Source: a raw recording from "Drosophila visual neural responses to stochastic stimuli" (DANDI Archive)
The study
The authors image neurons of the motion-detection circuit in the optic lobe of living fruit flies by two-photon microscopy during visual stimulation, and manipulate single cell types to ask how input timing relates to speed tuning. Direction-selective T4 (light edges) and T5 (dark edges) cells compare signals from neighbouring points; T4 receives inhibition from Mi4 and CT1.

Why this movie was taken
It is one recording of many, from manipulated and control flies. This female has Mi4 synaptic output blocked by tetanus toxin; T4 and T5 express GCaMP6f (brighter when calcium rises; 930 nm excitation). Left: fluorescence, fixed contrast. Right: dF/F against each pixel's 25th percentile, black -53.1% to white +790%. The clip covers 0 to 59.69 s in 195 frames, each averaging 4 raw frames (raw frames 1-780 of 12762; 13 Hz stated, while a series header says 3 Hz, taken to be an error). Scale and stimulus during the clip are not recorded. Stored frames appear already motion-corrected; black margins and jumps can remain, and 2 raw frames were shifted back. Stripes or uniform flicker are probably stray stimulus light. Bleaching is uncorrected. The clip was not chosen for its content and may be uneventful.

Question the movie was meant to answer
Does calcium in T4 and T5 neurons change over this minute with Mi4 output blocked and, if so, where and when?

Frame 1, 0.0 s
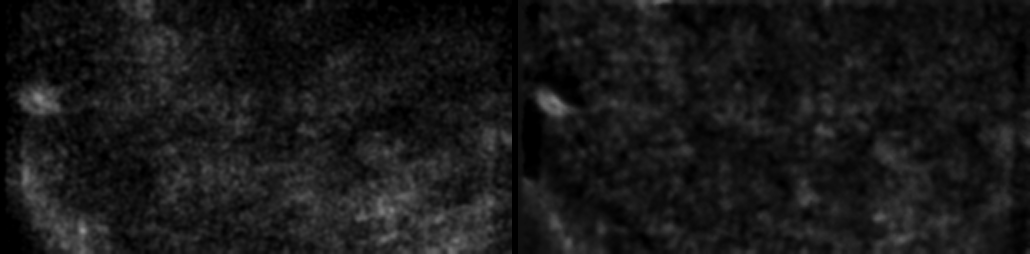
T4 and T5 are the fly's first direction-selective neurons. T4 dendrites in the medulla sample moving light edges and T5 dendrites in the lobula sample dark ones, and both send axons to the lobula plate, where each directional subtype fills its own layer. In a T4 dendrite, fast excitation is combined with inhibition from Mi4 and CT1 at a neighbouring point, so motion in the preferred direction depolarises the cell and admits calcium, which GCaMP6f reports. Here tetanus toxin stops Mi4 from releasing transmitter, so T4 loses one of its offset inhibitory inputs. T5 has no comparable direct input from Mi4. The recording asks how the cells respond without it, although one fly without a control cannot show the toxin's effect.

At the start, the population looks quiet. Faint, diffuse fluorescence, strongest along the lower neuropil, probably comes from many intermingled processes, perhaps lobula plate terminals, and most of it sits near baseline in dF/F, with no layer or group of terminals clearly active. One compact structure at the tissue margin is brighter, but its dF/F signal is flanked by a dark zone, so a slight displacement of bright tissue could explain it as well as a calcium rise.

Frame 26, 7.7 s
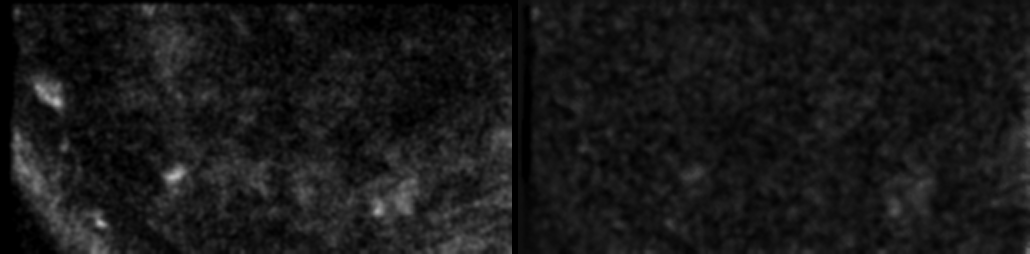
T4 and T5 remain mostly quiet, with at most weak, local calcium signals. One patch of neuropil, probably a cluster of neighbouring terminals or dendrites, stands out from the first second. It fluctuates, rises most clearly in dF/F at about 4.6 to 4.9 s, is weaker again by 5.5 to 6.8 s and recovers slightly by 7.7 s. A smaller punctum nearer the tissue margin brightens faintly by 7.7 s. Neighbouring processes stay near baseline, so a few cells may be receiving brief excitation, either from a small part of the visual field or spontaneously. The peak falls while the tissue is displaced furthest, from about 4 to 6 s, so movement or refocusing could account for part of it, and without the stimulus record neither signal can be tied to motion or to the Mi4 block.

The compact marginal structure stays bright after 1.2 s while its dF/F falls to near baseline, leaving only faint edges. This supports displacement, perhaps with a focus change, as the source of its first signal. Its intermittently darker centre suggests a cell body whose nucleus excludes GCaMP6f, though a cross-cut neurite bundle is possible.

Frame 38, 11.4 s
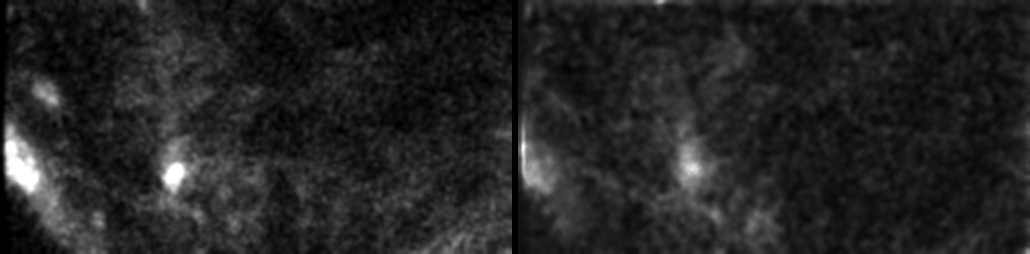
T4 and T5 calcium rises abruptly at the end of this interval, the first strong signal so far. Until 10.8 s the population stays quiet: the earlier active patch fades by 8.3 s and returns only weakly, while a few puncta flicker. At 11.1 s the persistent punctum deeper in the tissue almost doubles in fluorescence, and a small spot between it and the cell body-like structure lights for that moment. By 11.4 s, about 0.3 s later, the punctum is brighter still and part of the neuropil strip along the tissue margin has joined, at the end beside the cell body-like structure. Around the punctum, dF/F also rises in a diffuse halo and a faint trail, as expected if neighbouring arbors or terminals are active together, while much of the remaining neuropil stays near baseline.

The speed suits GCaMP6f, and onsets within about 0.3 s suggest shared visual drive. Tissue also shifts, however: a similar sideways displacement at 9.5 s caused no such brightening, but a focus change remains possible. Persistence and decay should help separate these. Neither signal can yet be linked to the Mi4 block.

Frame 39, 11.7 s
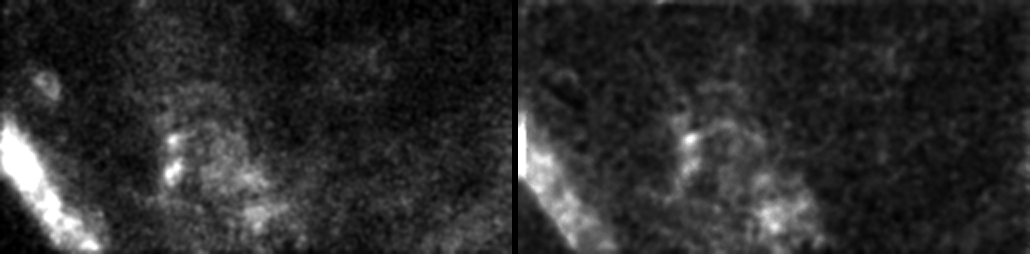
T4 and T5 calcium is now rising across more of the population, which strengthens the case for a real response. In about 0.3 s, the bright part of the marginal neuropil strip extends along nearly its whole visible length, and dF/F rises with it. Deeper in the tissue, the single punctum gives way to two adjacent ones, and the neuropil beyond them, where only a faint trail showed before, becomes a broad active patch joined to them by faint arcs.

Because T4 and T5 are arranged retinotopically, spread along a strip could mean that a moving edge is reaching neighbouring columns in turn. A shared input with different delays, or indicator still catching up in weaker cells, would look similar. The compact marginal structure shows a clearer dark centre, favouring a cell body, and does not brighten, which argues against stray light across the field. Its changed outline shows some shift or refocusing, which may partly explain the split punctum.

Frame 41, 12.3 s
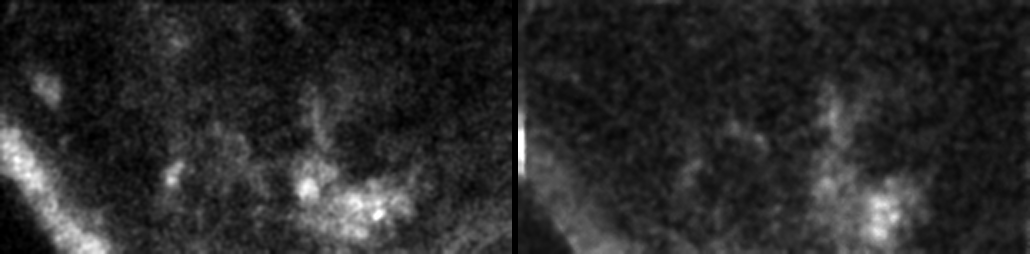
T4 and T5 calcium now moves through the deeper neuropil as a travelling patch of activity, the best evidence so far for a moving visual stimulus. The most active cluster shifts away from the marginal strip in two similar steps, at 12.0 and 12.3 s, while neuropil behind it dims and previously quiet neuropil ahead brightens. The marginal strip and cell body-like structure stay almost in place, so tissue displacement cannot explain this advance. Since neighbouring cells view neighbouring points, an edge crossing the visual field would probably recruit them in this order.

By 12.3 s a faint branch also rises from the patch, perhaps neurites or another row of terminals becoming active.

Calcium in the marginal strip falls over the same 0.6 s, and one of the two puncta vanishes while the other weakens. This fast decay suits GCaMP6f after brief drive, though a focus change could contribute to the lost punctum. Activity still reaches many cells with Mi4 blocked, but whether it is abnormal needs a control.

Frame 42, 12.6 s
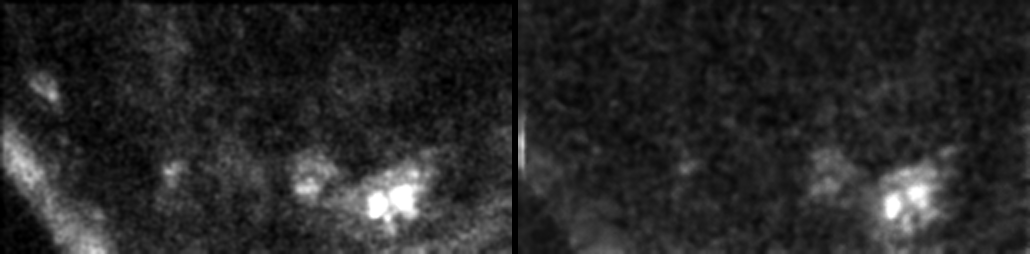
T4 and T5 calcium now concentrates in two adjacent puncta, probably strongly driven terminals or small clusters of them, while the response continues to move away from the marginal strip. Within 0.3 s the diffuse active patch sharpens into these two sites. Their dF/F reaches the top of the displayed range, much higher than the patch behind them and about as high as one of the puncta near the persistent site at 11.7 s. Weaker activity extends to neuropil just ahead, and the cluster behind persists but dims. This order fits a moving edge recruiting successive retinotopic neighbours, although this step is smaller than the previous two and mostly intensifies cells already active.

The faint branch nearly disappears, so whatever lit it was brief or left the focal plane. dF/F in the marginal strip keeps falling toward baseline, so its earlier rise was transient. The cell body-like structure shifts only slightly, too little to explain the new puncta, though a focus change could sharpen them.

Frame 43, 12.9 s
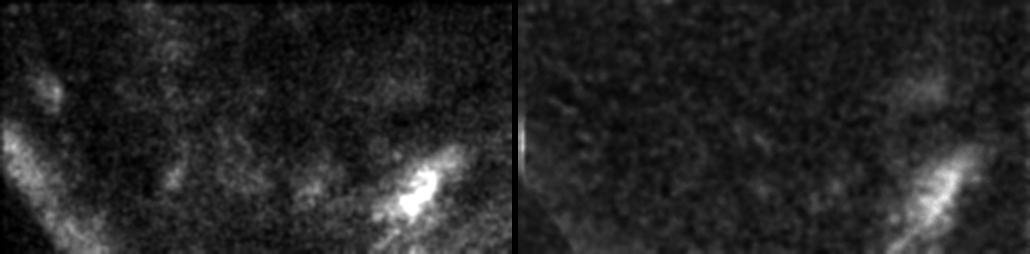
T4 and T5 calcium keeps advancing away from the marginal strip, now as a slanted band instead of two separate puncta. In about 0.3 s the puncta lose their sharp peaks, the cluster behind them drops almost to baseline, and neuropil ahead joins a continuous row of active processes. A straight edge could produce such a row by driving, at the same moment, the retinotopic neighbours that view points along its length. Processes within a single lobula plate layer, or a bundle of neurites, could look similar.

A faint second patch also rises in dF/F, separated from the band by quiet neuropil. It may be another arbor or layer receiving the same drive, but it is weak and needs to persist.

Peak dF/F is lower than at 12.6 s, so activity is spreading more than intensifying. The puncta fade fast even for GCaMP6f, so a slight focus change may contribute, although the cell body-like structure and marginal strip move only a little.

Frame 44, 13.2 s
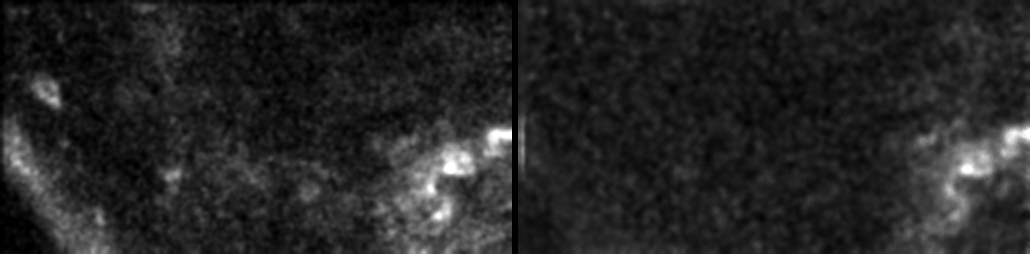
T4 and T5 calcium reaches new cells at the edge of the imaged region farthest from the marginal strip, continuing the advance. Within 0.3 s, a previously quiet site there becomes one of the strongest in dF/F, while most of the slanted band dims. What remains is a winding chain of puncta, with the brightest on the side toward the new site. This suits a moving edge that excites the next retinotopic neighbours as calcium falls in those already passed. The beads are probably boutons or small clusters of terminals, resolved once the diffuse signal around them drops.

The faint second patch has faded, so it gives little support for a separate arbor or layer. The marginal strip and cell body-like structure move only slightly, which argues against sideways displacement, but the switch from smooth band to sharp beads could partly reflect refocusing. Any further advance may leave the field, so a later loss of signal here would not prove that the response has ended.

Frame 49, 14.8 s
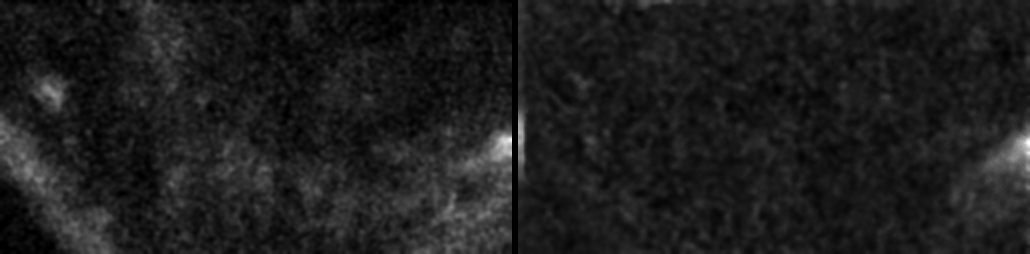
T4 and T5 calcium falls back across most of the imaged neuropil as the response retreats to the border farthest from the marginal strip, where it probably continues out of view. The border site intensifies and broadens at 13.5 s while the beaded chain behind it dims, completing the advance. By 14.8 s the chain is near baseline, and only a diffuse wedge at the border stays active. That site has lasted about 1.6 s, longer than those passed earlier, so its cells may receive slower or repeated drive, or different neighbours may be taking over there.

The decline is not purely calcium decay. Straight processes, probably neurites, appear beside the chain at 13.8 and 14.5 s but fade at 14.2 s, when some of the chain returns. Thin dF/F edges near the cell body-like structure at 13.8 and 14.5 s point to small tissue shifts, and its dark centre fills in, suggesting a focus change. These brief neurite signals are therefore weak evidence for new activity.

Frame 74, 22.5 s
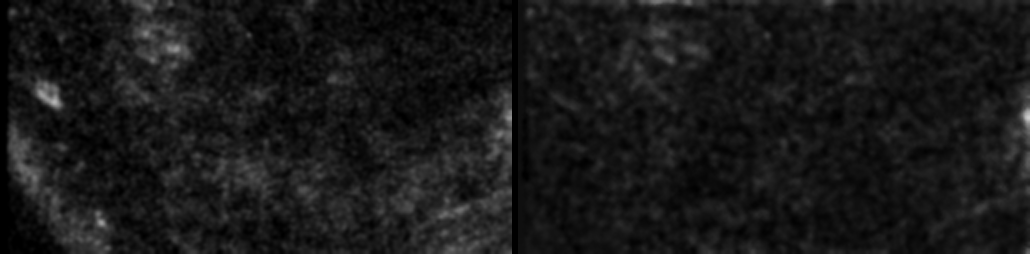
T4 and T5 calcium returns close to baseline across the imaged neuropil, but cells at the border farthest from the marginal strip stay active for several seconds more. The wedge there weakens to 16.0 s, brightens again from 16.3 to 16.9 s, starts to fall at 17.2 s, holds a low level until about 19 s and is almost gone at 20.0 s. GCaMP6f usually decays within about a second, so this long, uneven decline could reflect continued or repeated drive, perhaps from an edge lingering near the points these cells view. The second rise is less certain: short processes elsewhere near the border and diffuse fluorescence across much of the neuropil brighten with it as the tissue slides sideways, so refocusing probably contributes.

After a quiet spell at about 20 to 21.5 s, a compact spot at the border, a little away from the old wedge, and a cluster of puncta, probably boutons, in neuropil beyond the cell body-like structure brighten weakly from 21.8 s and are seen again at 22.5 s. They flicker while the tissue is again displaced, the persistent punctum is missing, and fine neurites and the cell body-like structure's dark centre sharpen. A shift in focal plane is therefore at least as likely as a new response.

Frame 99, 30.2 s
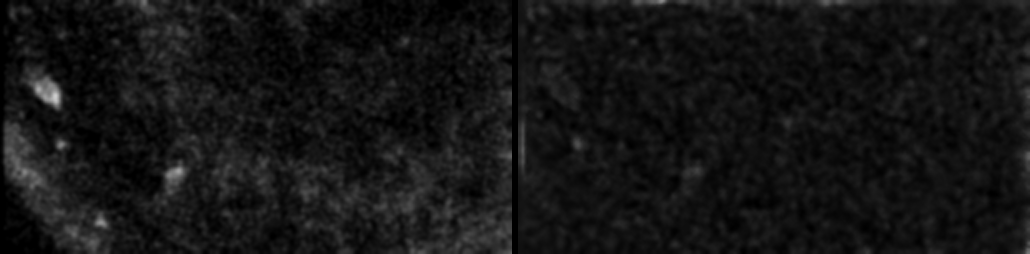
T4 and T5 give a second, weaker travelling response, then fall quiet. At 23.1 and 23.4 s, thin neurites and a few puncta, probably boutons, become active near the inner edge of the neuropil. At 23.7 s two puncta and a faint arc lie deeper, and from 24.0 to 25.2 s the active cluster moves steadily on to the border far from the marginal strip. It is dim by 25.8 s, and dF/F is near baseline by 26.5 s. Direction and pace match the first advance about 12 s earlier, but the peak is about half as high and covers roughly a fifth of the area, so a similar edge, weaker in effect, probably recurred. The persistent punctum stays in view from 23.7 s while the sites switch, which argues against refocusing as the cause.

The upper bouton cluster and border spot of 22.5 s are gone by 23.7 s, when the persistent punctum is back, so a change of focal plane may explain part of those earlier signals. The punctum stays bright to about 28 s with modest dF/F, then weakens, suggesting resting fluorescence and focus more than strong drive. The half of the marginal strip beside the cell body-like structure brightens modestly at 23.4 to 24.3 s, about 1.5- to 1.9-fold, and the other half hardly changes. Weak calcium is possible, but the tissue shifts back at that moment.

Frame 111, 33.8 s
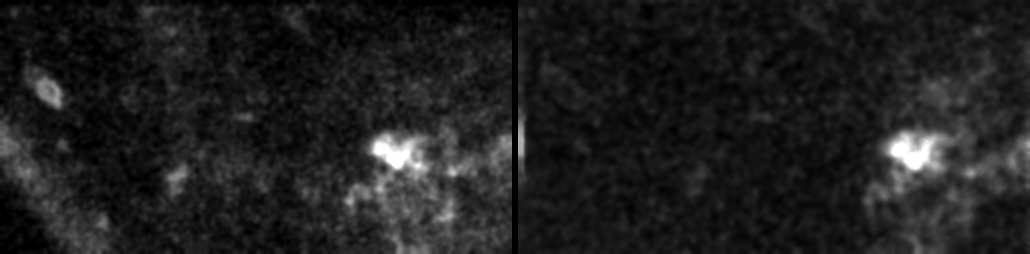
T4 and T5 calcium rises sharply again after the quiet spell, and this time activity enters from the border farthest from the marginal strip. The neuropil stays near baseline until 32.6 s. At 32.9 s a small group of processes lights at that border, at 33.2 s it is a broad, diffuse patch, and at 33.5 s branching processes farther inward join. At 33.8 s the border has mostly dimmed, while a compact cluster farther in, probably strongly driven terminals, reaches the top of the dF/F range and weaker branching neuropil is active around it.

These four successive positions run opposite to the two earlier advances, so an edge is probably crossing the visual field in reverse, which would recruit differently tuned subtypes. Separate groups with different delays could look similar, although the steady stepping favours a moving edge. The cell body-like structure barely moves, so displacement cannot explain the advance, although its dark centre returns, suggesting slight refocusing. The thin dF/F edges beside it at 30.8, 31.4 and 33.2 s probably reflect small shifts.

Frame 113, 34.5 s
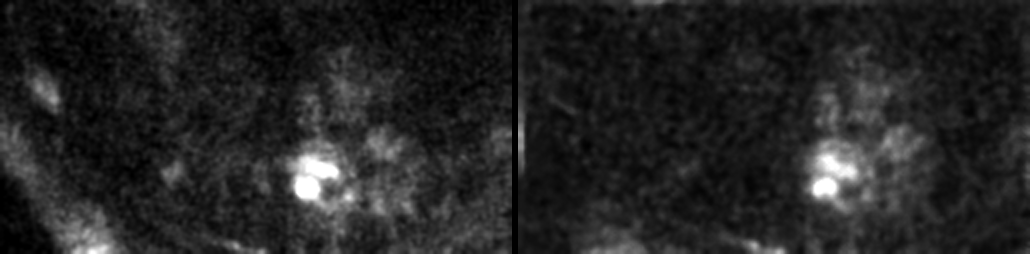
T4 and T5 calcium keeps moving inward from the far border toward the marginal strip, extending the reversed trajectory. The strongest cluster stays near saturation until 34.2 s, shifting only slightly, while weaker processes become active just ahead of it. By 34.5 s its site is nearly dark, and two puncta, probably terminals, are strongly active farther inward. The persistent punctum and cell body-like structure move far less than this step, which supports an edge probably recruiting retinotopic neighbours in reverse order. Dimmer patches beside and behind the puncta suggest that other arbors share the drive or are still decaying.

At 34.5 s, dF/F also rises in the marginal strip's near end, the end away from the cell body-like structure, where fluorescence roughly doubles, and along a thin process beside it. Calcium is probably starting there, ahead of the travelling cluster, but this is a single frame. The cell body-like structure gains a thin dF/F edge at 34.2 s and loses its dark centre, so slight movement or refocusing could contribute.

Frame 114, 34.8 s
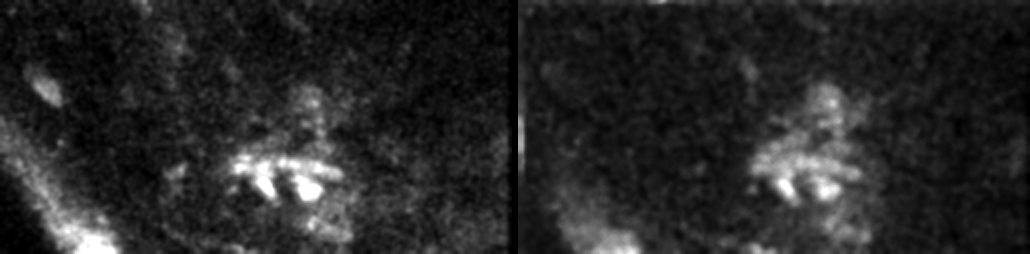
T4 and T5 calcium keeps advancing toward the marginal strip, but now by recruiting cells ahead while those behind stay active. In about 0.3 s, the two strong puncta give way to a comb-like row of processes that reaches farther inward, with a new elongated punctum, probably a terminal, near its leading end. The lower of the earlier puncta stays active at almost the same site, while the dimmer patches behind fade. A beaded column beside the row also strengthens, probably other arbors viewing points along the same edge. The cell body-like structure hardly moves, so displacement cannot explain the spread, though refocusing may sharpen the branches.

dF/F also rises further in the marginal strip's near end, which supports the onset at 34.5 s as real calcium. The strip responds before the travelling cluster reaches it, so the two probably do not form one continuous retinotopic sequence; the strip may belong to a separate layer or set of processes.

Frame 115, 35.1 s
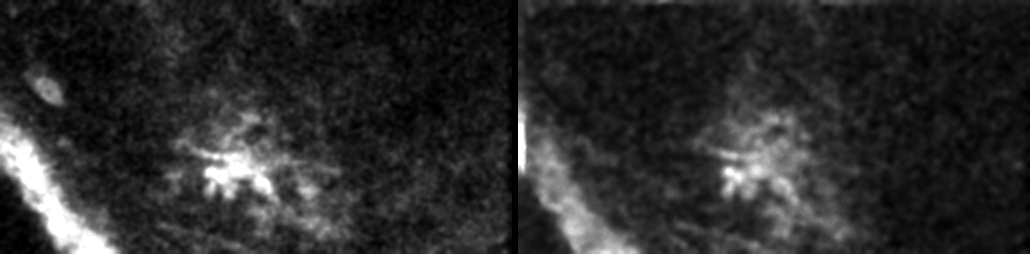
T4 and T5 calcium continues toward the marginal strip, and cells behind the front are now switching off. In about 0.3 s, a tight group of branched puncta, probably terminals, becomes the strongest site at the inner end of the old row. The elongated punctum that led at 34.8 s stays in place but dims, while the lower punctum behind it and the beaded column fall most of the way to baseline. Recruitment ahead with decay behind fits a reversed edge passing successive retinotopic neighbours.

The marginal strip now responds along nearly its whole visible length, with dF/F raised across its width, so real calcium is likelier than displacement. Its activity has spread toward the end beside the cell body-like structure in about 0.4 s; in the first advance it started at that end and spread the other way. The strip therefore reverses its own order when the deep response reverses, as expected if it too is retinotopic. It was also active early in the first advance, when deep activity lay at a similar inner position, so it may contain separate processes viewing an overlapping part of the visual field, instead of the next step in the deep sequence. The cell body-like structure stays put, but its dark centre returns, so slight refocusing may sharpen the branches.

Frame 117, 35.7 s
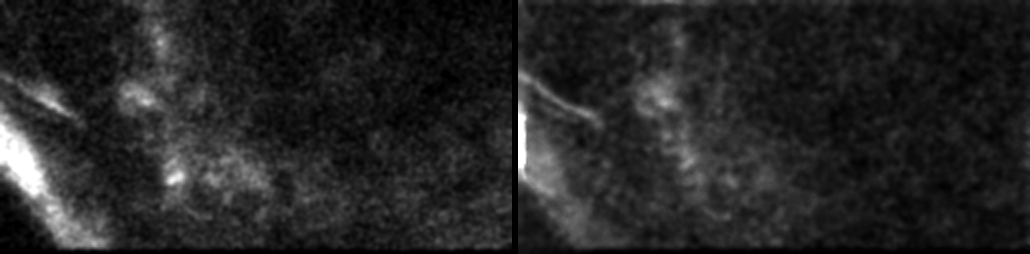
T4 and T5 calcium takes another step toward the marginal strip and then falls steeply, probably as the reversed edge leaves the points these cells view. At 35.4 s, the branched group breaks up into a few short processes, while a punctum just ahead and a separate cluster nearer the cell body-like structure become active. By 35.7 s the strong terminals are almost dark, leaving that cluster and a faint slanted column of processes along the innermost edge of the response. These may be neighbours viewing points along one edge.

The loss within about 0.3 s is fast even for GCaMP6f, and tissue movement clearly contributes. The cell body-like structure becomes a streak beside a thin line that is bright in dF/F, probably a neurite or tissue boundary brought into view. The marginal strip begins to dim at the end that lit first, while the end beside the cell body-like structure stays bright, so its decline follows the order of its onset and is probably calcium clearance more than displacement. A bright punctum with little dF/F, probably the persistent one, fits high resting fluorescence.

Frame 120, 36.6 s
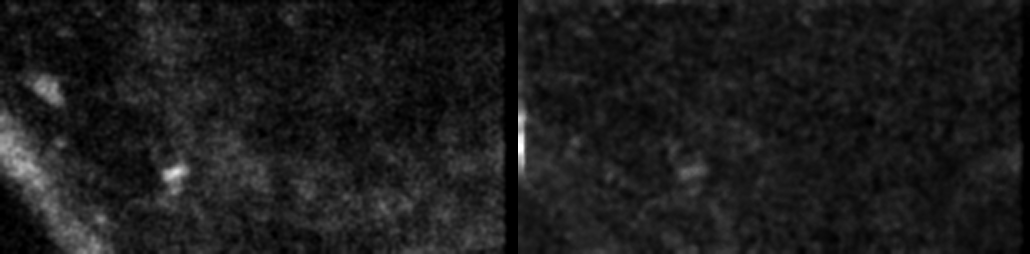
T4 and T5 calcium falls back close to baseline, ending the reversed response within the imaged neuropil. The cluster near the cell body-like structure and the slanted column have mostly faded by 36.0 s, and nothing continues the advance, as expected if an edge has left the points these cells view.

Processes in the marginal strip decline more gradually, over about 0.9 s, with fluorescence and dF/F falling together. The strip's outline is fairly steady from 36.3 to 36.6 s as it keeps dimming, so this part of its decline is probably real calcium clearance at a rate plausible for GCaMP6f.

At 36.0 s, dF/F rises in the persistent punctum and in a short patch of processes deeper in the tissue, behind the old front; the patch thins by 36.3 s and is gone by 36.6 s. It could be a brief late response, but the cell body-like structure regains its compact form then, with paired light and dark dF/F edges, so tissue movement is at least as likely.

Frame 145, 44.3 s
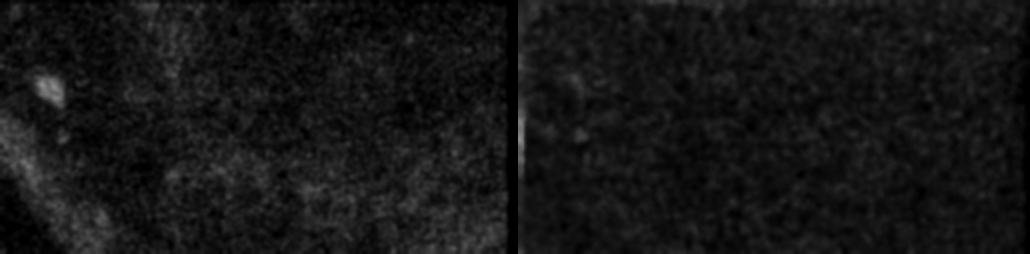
T4 and T5 stay quiet after the reversed response, with dF/F close to baseline across the deep neuropil and no site starting a new travelling sequence. Such long gaps suggest the responses are episodic and tied to discrete visual drive, and that blocking Mi4 does not leave these cells continuously active here.

The marginal strip dims further, mostly by about 39 s, and then holds a low level. This may be the slow tail of calcium clearance, although bleaching or refocusing could add to it. The persistent punctum weakens at 37.8 s, is barely detectable by 39.1 s and does not return. Because its dF/F was already low, it more probably left focus than lost calcium.

At 39.7 s a thin, straight process, probably a neurite, brightens in the neuropil near the cell body-like structure, while a thin bright dF/F edge and a dark dF/F zone appear at that structure. The pair fades by 40.0 s, recurs more weakly at 40.6 s and vanishes again. In-and-out appearance together with the shift explains them better as tissue movement than activity, as it does the intermittent bright edge at the field's border.

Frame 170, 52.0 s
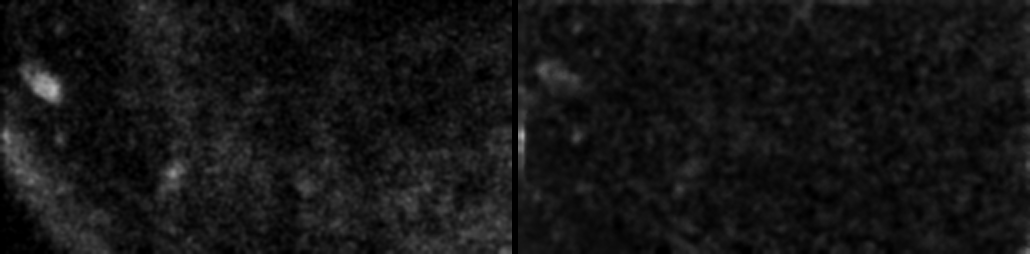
T4 and T5 calcium rises in a second reversed travelling response, then falls back to baseline in most of the deep neuropil. A trace at the border far from the marginal strip at 45.2 s becomes strongly active processes there at 45.5 and 45.8 s. Activity dims almost to baseline at 46.5 s, then a branched cluster midway inward is active at 46.8 s. A beaded column of processes peaks at 47.7 s, and a compact cluster near the cell body-like structure, probably terminals of neighbours viewing points along one edge, at 48.0 s. The cell body-like structure moves far less than this sequence. It begins about 12 s after the first reversed response, moves at a similar pace and lasts similarly long, so a similar edge probably recurred. It is weaker, with active area at its peak about a quarter as large. The marginal strip hardly responds: at most a brief, slight rise at its end away from the cell body-like structure at 46.8 to 47.1 s, against about fourfold in the first reversed response.

A small deeper patch lights at 47.4 s as the front passes, brightens again to a peak at 48.9 s, after the front has left, then fades over about 2 s. It may be a late response or refocusing. The persistent punctum returns by 47.4 s and stays with low dF/F, supporting its earlier loss as a focus change. The cell body-like structure's slight dF/F rise from 49.5 s may have the same cause.

